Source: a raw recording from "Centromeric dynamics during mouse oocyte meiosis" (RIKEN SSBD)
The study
The collection contains confocal time-lapses of mouse oocytes on SUMO, PIAS ligases, Sgo2 and PP2A at centromeres, and on centromeric cohesion.

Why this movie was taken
It is one of several recordings of oocytes expressing mEGFP-PIAS1, a SUMO ligase; others in the set express a dominant-negative C350S form, PIAS1(dn). This oocyte has the form not labelled dn. Left panel: fluorescence, with mEGFP-PIAS1 in green and H2B-mCherry (chromosomes) in magenta, a maximum projection of 10 planes 2.7 µm apart, so depth is lost and overlap need not mean contact. Right panel: transmitted light, middle plane only. There are 105 frames about 9.46 min apart, from 0 to 983.4 min; 0.094 µm per pixel, field 30 µm. Time zero is the start of the file; the meiotic stage there is not recorded, and no treatment time is given. Jumps of the whole field are probably the microscope re-centring. Images are smoothed, gamma 0.8, with one fixed contrast per channel, so a weak channel may show mostly background; bleaching is uncorrected. One frame is missing and black. The recording was not chosen for what it shows.

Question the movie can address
Where is the PIAS1 fusion relative to the chromosomes, and does its distribution or brightness change over the recording?

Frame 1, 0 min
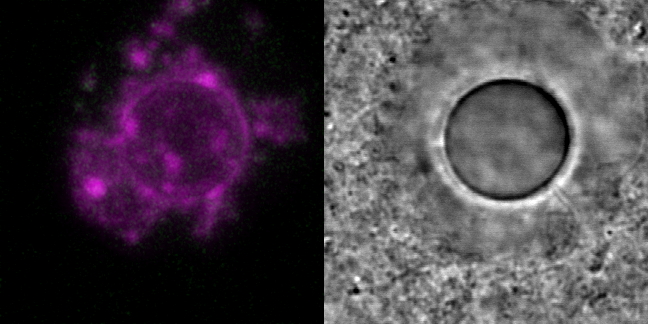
This mouse oocyte is still in prophase I arrest, with its nucleus, the germinal vesicle, intact. In transmitted light, granule-free nucleoplasm about 25 µm across surrounds one large, smooth nucleolus (about 11 µm) and gives way to granular cytoplasm. H2B-mCherry shows decondensed chromatin wrapping the nucleolus as a nearly complete rim, with strands and patches extending outward. This resembles the "surrounded nucleolus" arrangement, which in other work marks fully grown, transcriptionally quiet oocytes able to resume meiosis. The brightest H2B spots on and near the rim are probably pericentromeric heterochromatin, though no centromere marker confirms it.

When arrest lifts, CDK1 activation normally dissolves the nucleolus and nuclear envelope, condenses the bivalents and allows a spindle to form. Homologs then separate at anaphase I, while Sgo2–PP2A protects centromeric cohesin so that sister chromatids stay together until meiosis II. PIAS1 is an E3 ligase that helps transfer SUMO to target proteins. The recording asks where the fusion sits relative to the chromosomes and whether that changes.

mEGFP-PIAS1 is already in the nucleus, faint but specific: it follows the chromatin rim and outer patches, about three- to fivefold above chromatin-poor nucleoplasm, and is almost absent from the cytoplasm. SUMO itself is enriched along this heterochromatin rim in other surrounded-nucleolus oocytes (PMC9194678), so the ligase may sit among its substrates.

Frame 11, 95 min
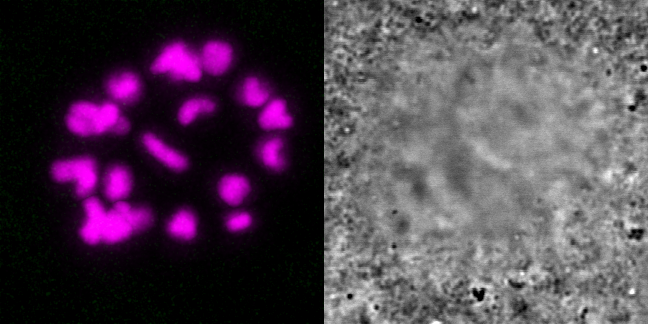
The oocyte has resumed meiosis, confirming the competence suggested by its surrounded nucleolus. The nuclear boundary and the large nucleolus were still present at 28 min. By 38 min both had gone, apart from a small round body that may be a nucleolar remnant, so germinal vesicle breakdown fell within that 10-min window. This abrupt change fits rising CDK1 activity. Chromatin compacted over the same period, concentrating H2B-mCherry into bright bodies that first lay crowded together.

The chromosomes then separated and moved outward over about 50 min. One at 47–76 min is a closed ring, the shape expected of a bivalent with chiasmata on both arms. They now form an open array about 22 µm across, with a few projected inside. In other mouse oocytes, a growing microtubule ball carries bivalents to its surface at this stage; that probably applies here, though microtubules are unlabelled. Granular organelles remain largely excluded from this region.

mEGFP-PIAS1 has left the chromatin. Its nuclear signal roughly halved by 28 min, while the nuclear boundary was still visible, and from 38 min onward the condensed chromosomes show none. Early leakage through a weakening envelope, followed by dilution into the whole cytoplasm, would explain this, but condensed chromosomes have also failed to hold the fusion. Because H2B-mCherry is brighter now and the mEGFP channel is empty over it, bleed-through is negligible.

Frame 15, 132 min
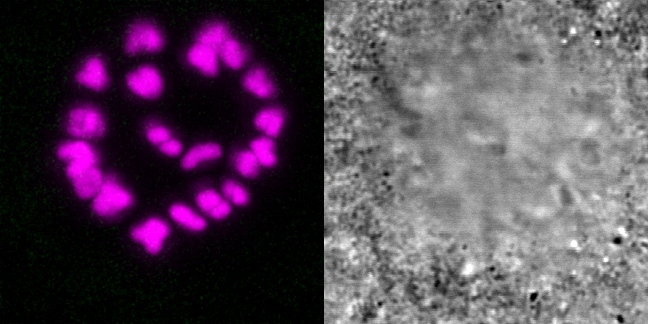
The oocyte is in prometaphase I, and its bivalents are now better separated around a nearly round array, clearest at 123 min. The array stays about 22 µm across, so outward spreading has largely stopped while individual bivalents shift within it. About 20 bodies can be distinguished at 132 min, close to the 20 bivalents expected in mouse. A shell of chromosomes covering a whole sphere should project many across its middle, yet only two or three lie there. That favours a belt seen roughly end-on, like the prometaphase belt known from other mouse oocytes, although chromosomes outside the imaged depth would be missed.

Bivalents are also compacting or reorienting: a central rod shortens and becomes two-lobed by 113 min, perhaps revealing its two homologs, though tilting could contribute. Granular organelles still remain largely outside.

mEGFP-PIAS1 stays at background, so any binding to these chromosomes is below detection.

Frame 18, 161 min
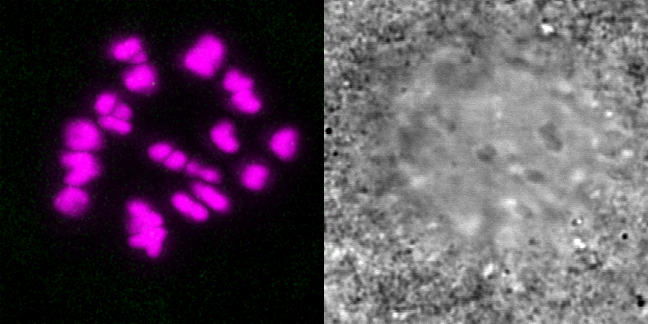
The oocyte is still in prometaphase I, but its bivalents are leaving the round belt, probably as spindle microtubules draw them into a new arrangement. By 161 min the rim has gaps and clusters, and several bivalents lie inside it, while the array still spans about 22 µm. Some inner bivalents also appear as dark bodies in the middle transmitted-light plane, so they probably lie within the array rather than above or below it.

Several elongated or two-lobed bivalents in the interior and nearby rim now share one oblique direction. A central rod turned toward that direction between 132 and 151 min. This could be homologs starting to align with an emerging spindle axis, but neither kinetochores nor poles are labelled. In-plane alignment weakens the simple end-on belt view, unless the belt has tilted or its order is loosening.

mEGFP-PIAS1 remains near background. One tiny speck at a chromosome edge at 161 min is too brief and isolated to count as recruitment.

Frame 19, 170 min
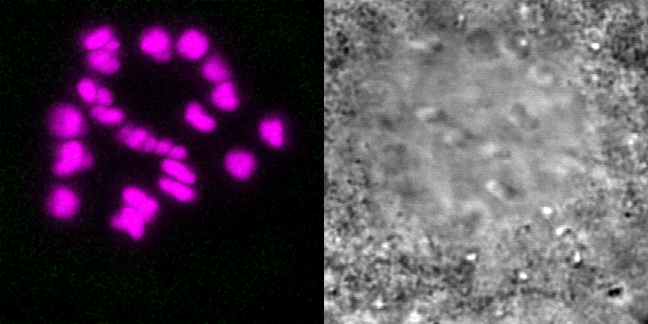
The oocyte is still in prometaphase I, and its bivalents continue to move individually within an array that remains about 20–22 µm across. Most of the set shifts together, probably through whole-field drift, but several inner bivalents move a further 1–2 µm relative to their neighbours. They now make a curved row from the rim into the interior. Several row members are recognisable in the middle transmitted-light plane, so depth projection alone does not create it.

Two rod-shaped bivalents in this row now lie side by side with parallel long axes, as expected if their homologs are pulled along a shared spindle axis. Others lie nearly end to end and many remain at the rim, so this is at most local ordering, not a metaphase plate. A fused-looking pair at the rim has also separated into two bodies.

mEGFP-PIAS1 remains near background; the speck seen at 161 min has gone, supporting its dismissal as recruitment.

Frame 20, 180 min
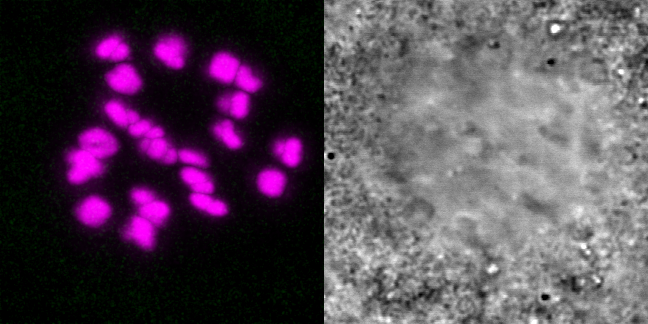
The oocyte remains in prometaphase I, and its bivalents keep rearranging without forming a metaphase plate. After allowing for a shared shift of roughly 2–2.5 µm, probably mostly re-centring, one bivalent has moved about 1–1.5 µm further along the inner row, closing up on its neighbour. At the row's far end, three rod-shaped or two-lobed bivalents now lie in a stepped stack with similar long axes, where two did before.

Several bivalents in the row still point along it. In a metaphase plate their homologs would be pulled across it toward opposite poles, so this row is probably a transient alignment on uneven microtubule contacts, though the spindle is unlabelled. Bivalents at the rim also move independently: one overlapping pair has separated while two others now overlap in projection. One of these has a slightly dim centre, possibly another ring bivalent. The array still spans about 20–22 µm, so it is not yet contracting.

mEGFP-PIAS1 remains near background, with no detectable chromosomal enrichment.

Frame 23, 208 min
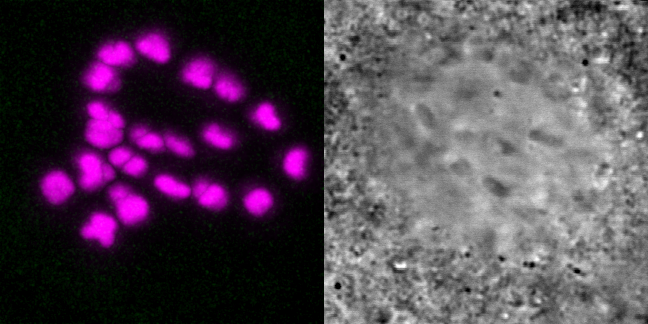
The oocyte is still in prometaphase I. The inner row seen at 180 min has broken up, supporting the view that it was transient. Its far end pulled away by 189 min, and the two stacked rods there slid past each other to lie nearly end to end by 208 min.

Six or so inner bivalents nevertheless keep a similar oblique long axis. Several appear as dark bodies in the middle transmitted-light plane, so they lie within the array. An orientation that outlasts the row is better explained by homologs pulled along an emerging spindle axis.

The array has widened from about 22 to 25 µm in one direction while staying near 20 µm across the other. One bivalent moved outward about 4–5 µm relative to its neighbours, and another separated outward on the opposite side. Elongation of the microtubule ball toward bipolarity could explain this, although the array's long axis only roughly matches the rods and the spindle is unlabelled.

mEGFP-PIAS1 remains near background.

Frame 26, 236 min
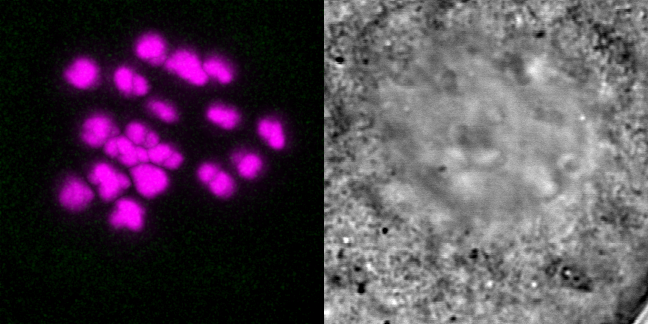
The oocyte is still in prometaphase I, but its bivalents are becoming more consistently oriented, probably because more homolog pairs are being stretched along a common spindle axis. By 236 min about ten share one oblique direction, now including several at the rim. An inner rod becomes two-lobed by 227 min, its cleft lying across that axis, as expected if homologs are pulled apart while chiasmata hold them, though rotation could also reveal the lobes.

The array has contracted from about 25 to 21 µm along its longer dimension, largely because an outlying bivalent moved about 3–4 µm inward by 217 min. The widening at 208 min was therefore transient and is weak evidence for spindle elongation. Several inner bivalents have gathered into a tight group, but no plate across the shared axis has formed: alignment is preceding congression.

A sliver of the oocyte edge has entered view; refocusing could explain this, so spindle migration is not established. mEGFP-PIAS1 remains near background.

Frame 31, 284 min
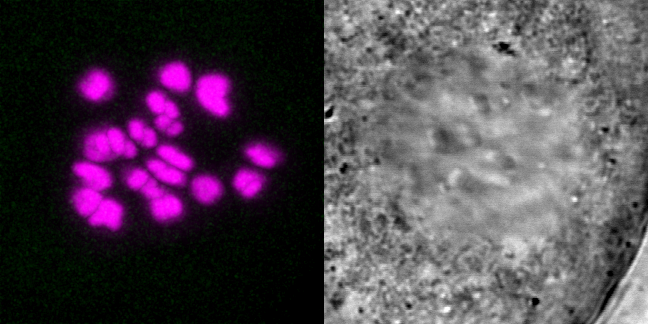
The oocyte is still in prometaphase I, but congression has begun: several bivalents that already shared an orientation are now sliding side by side, probably on a spindle that has become more clearly bipolar. A rod near the rim moves about 3–4 µm inward relative to an inner bivalent, mostly between 255 and 265 min, and lies parallel against it by 274 min. Another two bivalents, end to end from 246 to 274 min, are stacked by 284 min. Unlike the row at 180 min, this loose inner band has its rods pointing obliquely across it, as expected if homologs are pulled toward opposite poles. It is not yet a plate, since a cluster on one side and two bivalents on the other remain outside it.

The array has contracted from about 21 × 19 to 19 × 16 µm. The visible oocyte edge now lies about 4 µm closer to it, which fits early spindle migration, but a change of focal plane could also explain this.

mEGFP-PIAS1 is still faint, but a haze inside the oocyte has been rising slowly since about 95 min, probably as new fusion is translated. By 274–284 min the chromosomes are marginally brighter than the cytoplasm around them, the first hint of binding since germinal vesicle breakdown.

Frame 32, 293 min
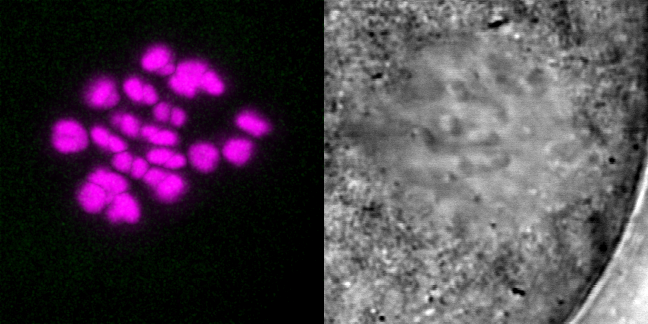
The oocyte remains in prometaphase I, and its bivalents appear to be turning together, probably because spindle microtubules increasingly couple them. Besides a shared shift, bivalents on opposite sides moved in opposite senses around the array's centre, and two adjacent inner rods turned the same way, by roughly 10–15°. Spindle rotation would explain this, but so would rotation of the whole oocyte.

Several inner bivalents also show clearer paired lobes along their long axes, two with narrow gaps between the lobes. This is probably tension separating homologs that chiasmata still join, though tilting could contribute. It is not anaphase: the lobes remain paired.

Congression continues unevenly. About five bivalents now form a short stack with their axes crossing it, and one outlier probably moved 2–3 µm inward, while another appears to have moved outward. The array measures about 20 × 17 µm, so contraction has paused. The oocyte edge shifted broadly with the chromosomes, giving no further support for migration. mEGFP-PIAS1 remains near background.

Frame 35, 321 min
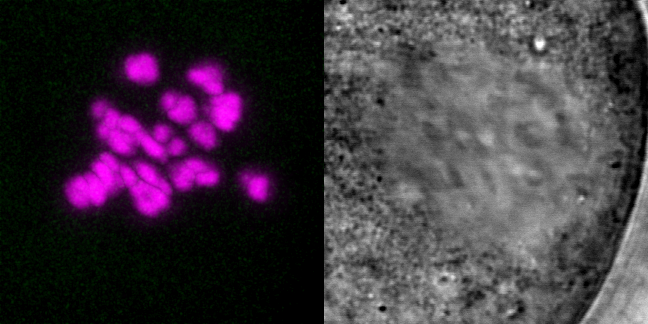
The oocyte is still in prometaphase I, and its bivalents have continued turning together, which strengthens the coupling suggested at 293 min. Upper, outlying and opposite bivalents circulated in the same sense, and the inner rods turned with them, by roughly 30° over 28 min. A microtubule-coupled array rotating as a unit would explain this. Whole-oocyte rotation would too, since the smooth cortex offers no landmark to exclude it.

Congression advanced within this rotation. A bivalent on one flank moved about 3–4 µm inward to join the oblique rods by 312 min, and two on the other closed onto the stack's end, leaving one clear outlier. The array is now about 19 × 15 µm. Even so, a gap opened within the stack by 321 min, and several bivalents remain to one side, so there is no plate.

One small inner bivalent looked two-lobed at 293 min, rounder at 303–312 min and two-lobed again now. Its lobes therefore probably depend partly on tilt, weakening my tension reading for it. mEGFP-PIAS1 remains near background.

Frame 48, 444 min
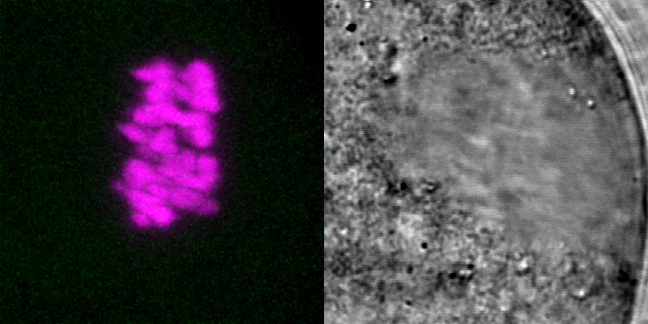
The oocyte has brought its bivalents into a compact metaphase I-like plate, the first in this recording. From 340 to 378 min, more bivalents became long, parallel rods, yet the array stayed ragged. By 407 min they had packed into a band crossed by their long axes, as expected if homologs are pulled toward opposite poles while chiasmata hold them together. One bivalent still lagged at 435 min and had joined the band by 444 min. The array has narrowed from about 19 × 15 to 16 × 9.5 µm. It remains uneven, with no sign of anaphase.

Rods and band turned together by roughly 25–40° from 407 to 444 min, but the rods had turned the opposite way from 378 to 407 min. The turning noted at 321 min is therefore rocking, not steady rotation; spindle or whole-oocyte motion could cause it. Streaks parallel to the rods in the organelle-poor zone probably reflect spindle fibres. The plate remains about 14 µm from the cortex, so migration is unsupported.

mEGFP-PIAS1 has more than doubled inside the oocyte since 321 min and its haze ends at the cell edge, so the fusion is accumulating; fixed autofluorescence would not rise this way. It is also returning to the chromosomes: from about 400 min a diffuse signal follows their outline, and at 444 min they are roughly 1.5 times as bright as their surroundings. H2B-mCherry has not brightened in step, so bleed-through cannot account for it. No discrete spots are resolved yet.

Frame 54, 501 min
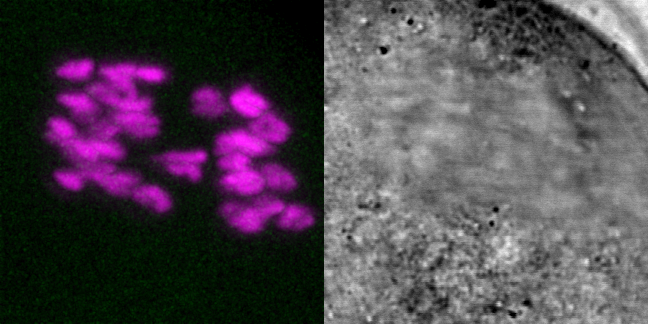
The oocyte has entered anaphase I, roughly 7.5–8 h after germinal vesicle breakdown. The chromosomes formed one mass at 492 min, but at 501 min two sets lie about 14 µm apart, so most of the separation took less than 10 min. This abruptness fits APC/C activation and separase cutting arm cohesin, which releases chiasmata across the set. Beforehand, the plate opened a gap and one bivalent strayed toward the cortex at 463 min, then apparently rejoined. Tapered rods by 492 min suggest strong poleward pull.

A forked chromosome lags between the sets, its point toward the deeper one. This is probably a late-moving dyad: sister arms splay while the centromere leads, as expected if Sgo2–PP2A protected centromeric cohesin. Overlap could also produce the fork. Another body trails the cortical set.

Streaks follow the separation axis, supporting a spindle identity. Its centre remains about 13 µm from the cortex, with no polar body visible. mEGFP-PIAS1 kept building on the chromosomes, reaching almost twice the surrounding haze at 492 min, and stays faintly on both sets as they part; the midzone between them shows none.

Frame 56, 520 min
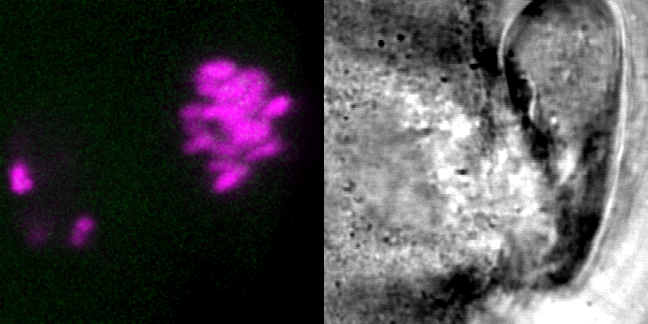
The oocyte is completing anaphase I and extruding what will probably become its first polar body. By 511 min the sets lie about 17 µm apart with nothing between them: the forked chromosome no longer lags, so it was delayed rather than stuck, although the set it joined cannot be traced. The cortex has meanwhile bulged around the outer set and indented beside it. By 520 min a deep cleft, probably an actomyosin furrow, separates much of an 11-µm-wide bulge from the oocyte. The outer set has packed into a compact mass, but in projection it overlaps the cleft, so full enclosure and abscission are not established.

Only two or three bodies of the inner set remain visible, one faint. That set has probably moved partly out of the imaged depth and field as the spindle tilted; chromatin loss is unlikely.

mEGFP-PIAS1 is now gathering on both chromosome sets. At 511 min its weak signal turns grainy, with brighter points on each set, and by 520 min the outer set stands about 2.3-fold above the surrounding haze. Binding therefore strengthens as soon as the homologs have parted. The region between the sets remains at the haze level.

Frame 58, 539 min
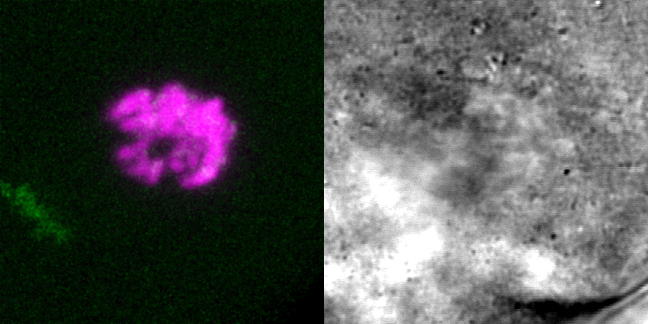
The oocyte is in late anaphase or telophase I, and mEGFP-PIAS1 has appeared at a second site away from the chromosomes, probably the spindle midzone. At 530 min it forms a diffuse patch about 13 µm from the visible chromosome set; by 539 min it is a brighter band, about 8 µm long and 2 µm wide, lying roughly across the direction to the chromosomes. Nothing similar appeared between the sets at 501–520 min, so this fits late recruitment to antiparallel microtubules, sharpened as the furrow compacts them. Tilting edge-on could also narrow it. The other set is out of view here, but in a second oocyte expressing the same fusion a matching band forms between both sets at the furrow and then tightens, which supports a midzone position.

The visible chromosomes form a ring-like cluster about 10 µm across, as when a set turns to face the viewer. Whether they are the outer or the retained set is uncertain, because the imaged plane changes abruptly between these frames. mEGFP-PIAS1 is also on them: its points sharpen from 530 to 539 min and the set averages more than twice the haze, too uneven to be bleed-through.

The bulge at 530 min still joins the oocyte through a neck about 19 µm wide in that plane, so the 520-min cleft was not near-complete division.

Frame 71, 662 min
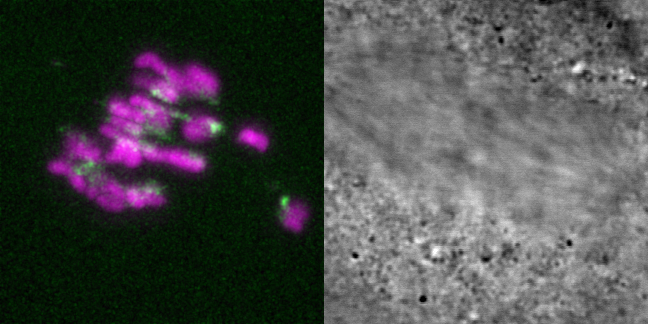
The oocyte has gone directly into meiosis II without visible chromatin decondensation, and mEGFP-PIAS1 surges on the chromosomes and then falls back. Spots are distinct by 548–558 min, sharpen at 577 min and become bright patches at many dyad ends or edges by 605 min. Many lie beside H2B-mCherry, so bleed-through cannot explain them. Mouse centromeres lie near chromosome ends, so these may be centromeres or kinetochores, but without a marker telomeric ends remain possible.

The set spreads into a band about 22 µm long by 605 min, and dyads scatter by 624 min, some to the field edges, as PIAS1 draws out into strands along the same oblique axis, probably stretched by microtubules. Spindle-like streaks are clear by 643 min. By 662 min most dyads are parallel and regrouping; two remain outside. Chromosomal PIAS1 peaked around 596–615 min, roughly 100 min after anaphase I, and has since fallen to about half. The cytoplasmic haze did not fall with it, so release is more likely than bleaching. Recruitment thus rises as meiosis II begins and relaxes as the new spindle takes hold.

The midzone-like band is out of view by 548 min. The set followed from 539 min now has a large spindle in granular cytoplasm, so it is probably the oocyte's retained set.

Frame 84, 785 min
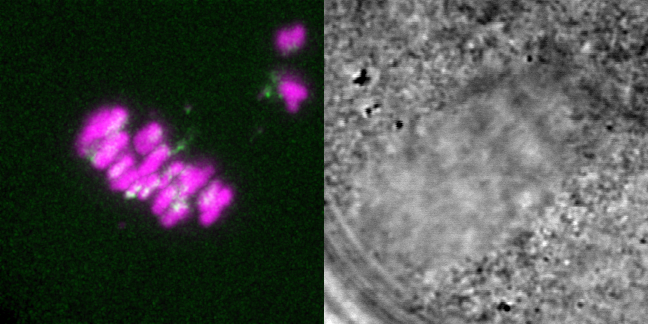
The oocyte has congressed most of its dyads into a metaphase II-like plate. The parallel dyads form a ragged band about 14 × 11 µm by 700 min, then tighten to roughly 15 × 6 µm by 785 min. No set-wide separation follows, which fits the CSF-maintained arrest of unfertilised eggs, but it is early to judge.

Dyads, plate and spindle zone turned together by about 60°, mostly after 719 min, so the spindle or the whole oocyte rotated. The plate now roughly parallels a visible cortex about 10 µm away, with the spindle axis pointing toward it.

Alignment is incomplete. One body stays about 16 µm from the plate's centre, sometimes leaving the field. A second appears at 747 min only about 8 µm from the centre, between plate and outlier, so it probably slipped off the plate; it then moves out steadily to about 15 µm by 785 min, perhaps through unstable or one-sided attachment.

mEGFP-PIAS1 on the dyads reaches a low at about 700–720 min, then recovers by more than half by 785 min. This reversal, with the haze nearly steady, points to exchange on and off chromatin rather than bleaching. Thin strands also extend beyond H2B-mCherry along the spindle axis, some between plate and outliers, perhaps stretched centromeric material or microtubule-associated protein.

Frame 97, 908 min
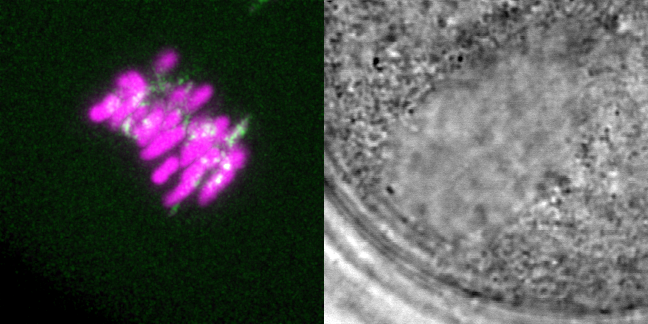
The oocyte has not kept the tight metaphase II-like plate it formed by 785 min, but it has recovered one of its two outlying dyads. The dyads loosen from 823 min into an array about 16 × 12 µm at 851 min, then regroup as long parallel rods in a band about 15 × 9 µm by 908 min. They never split into two sets, so this is reversible loss of alignment, not anaphase, and probably reflects unstable kinetochore attachments. Rods and spindle zone also steepen by about 20° by 870 min and swing back, so some apparent broadening could come from rocking and tilt.

The two outliers overlap by 804 min. At 832 min one lies only about 10 µm from the plate's centre, its PIAS1 patch leading, and by 842 min a body trailing PIAS1 joins the plate's edge; only one outlier, about 15–16 µm away, is seen afterwards. Which of the two came back cannot be told. Such a return means its attachment could still be corrected. The other goes to the field edge and leaves only a mEGFP-PIAS1 strand in view at 908 min. PIAS1 lies on its plate-facing side, perhaps marking a centromere pulled back from beyond the nearer pole.

On the dyads, PIAS1 climbs until about 813–830 min and then holds, as patches and axial strands. At 851 min, a patch lies near the junction of a forked dyad, weakly supporting a centromeric position.

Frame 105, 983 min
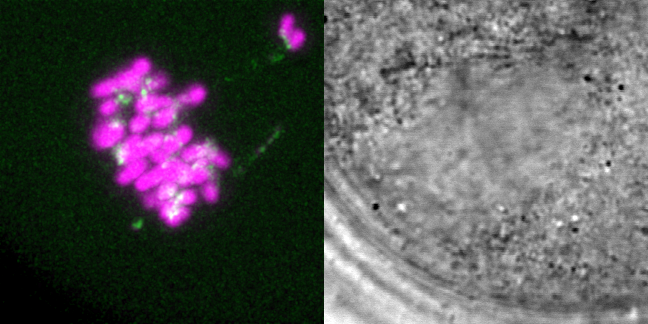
The oocyte ends the recording in meiosis II with an uneven metaphase-like plate and no anaphase. The dyads never separate into two sets; the band becomes more ragged, ending at about 16 × 10 µm. Nearly 200 min without segregation since 785 min strengthens the CSF-arrest reading, although imperfect attachments could also hold it through the spindle checkpoint. Rods and band turn together by roughly 15–25°, continuing the rocking.

The remaining outlier returns to view and resolves into two lobes by 955 min, close in size to one dyad and perhaps its two sisters. It stays about 15–16 µm from the plate's centre and turns with it, so unlike its former companion it has not congressed. mEGFP-PIAS1 again faces the plate, with a faint dotted track leading toward it.

PIAS1 persists on the dyads at a steady level, but also forms a thread about 6 µm long on the deeper side of the plate and a spot on the cortical side, both without detectable H2B-mCherry. Stretched centromeric material or spindle association could explain these, so not every PIAS1 signal should be read as a centromere. Over the recording, the fusion left the chromatin at germinal vesicle breakdown, returned faintly in meiosis I, surged after anaphase I, dipped and recovered. Slow fusion build-up may explain the gradual return, but not the surge and dip, which must reflect changing affinity for the chromosomes.

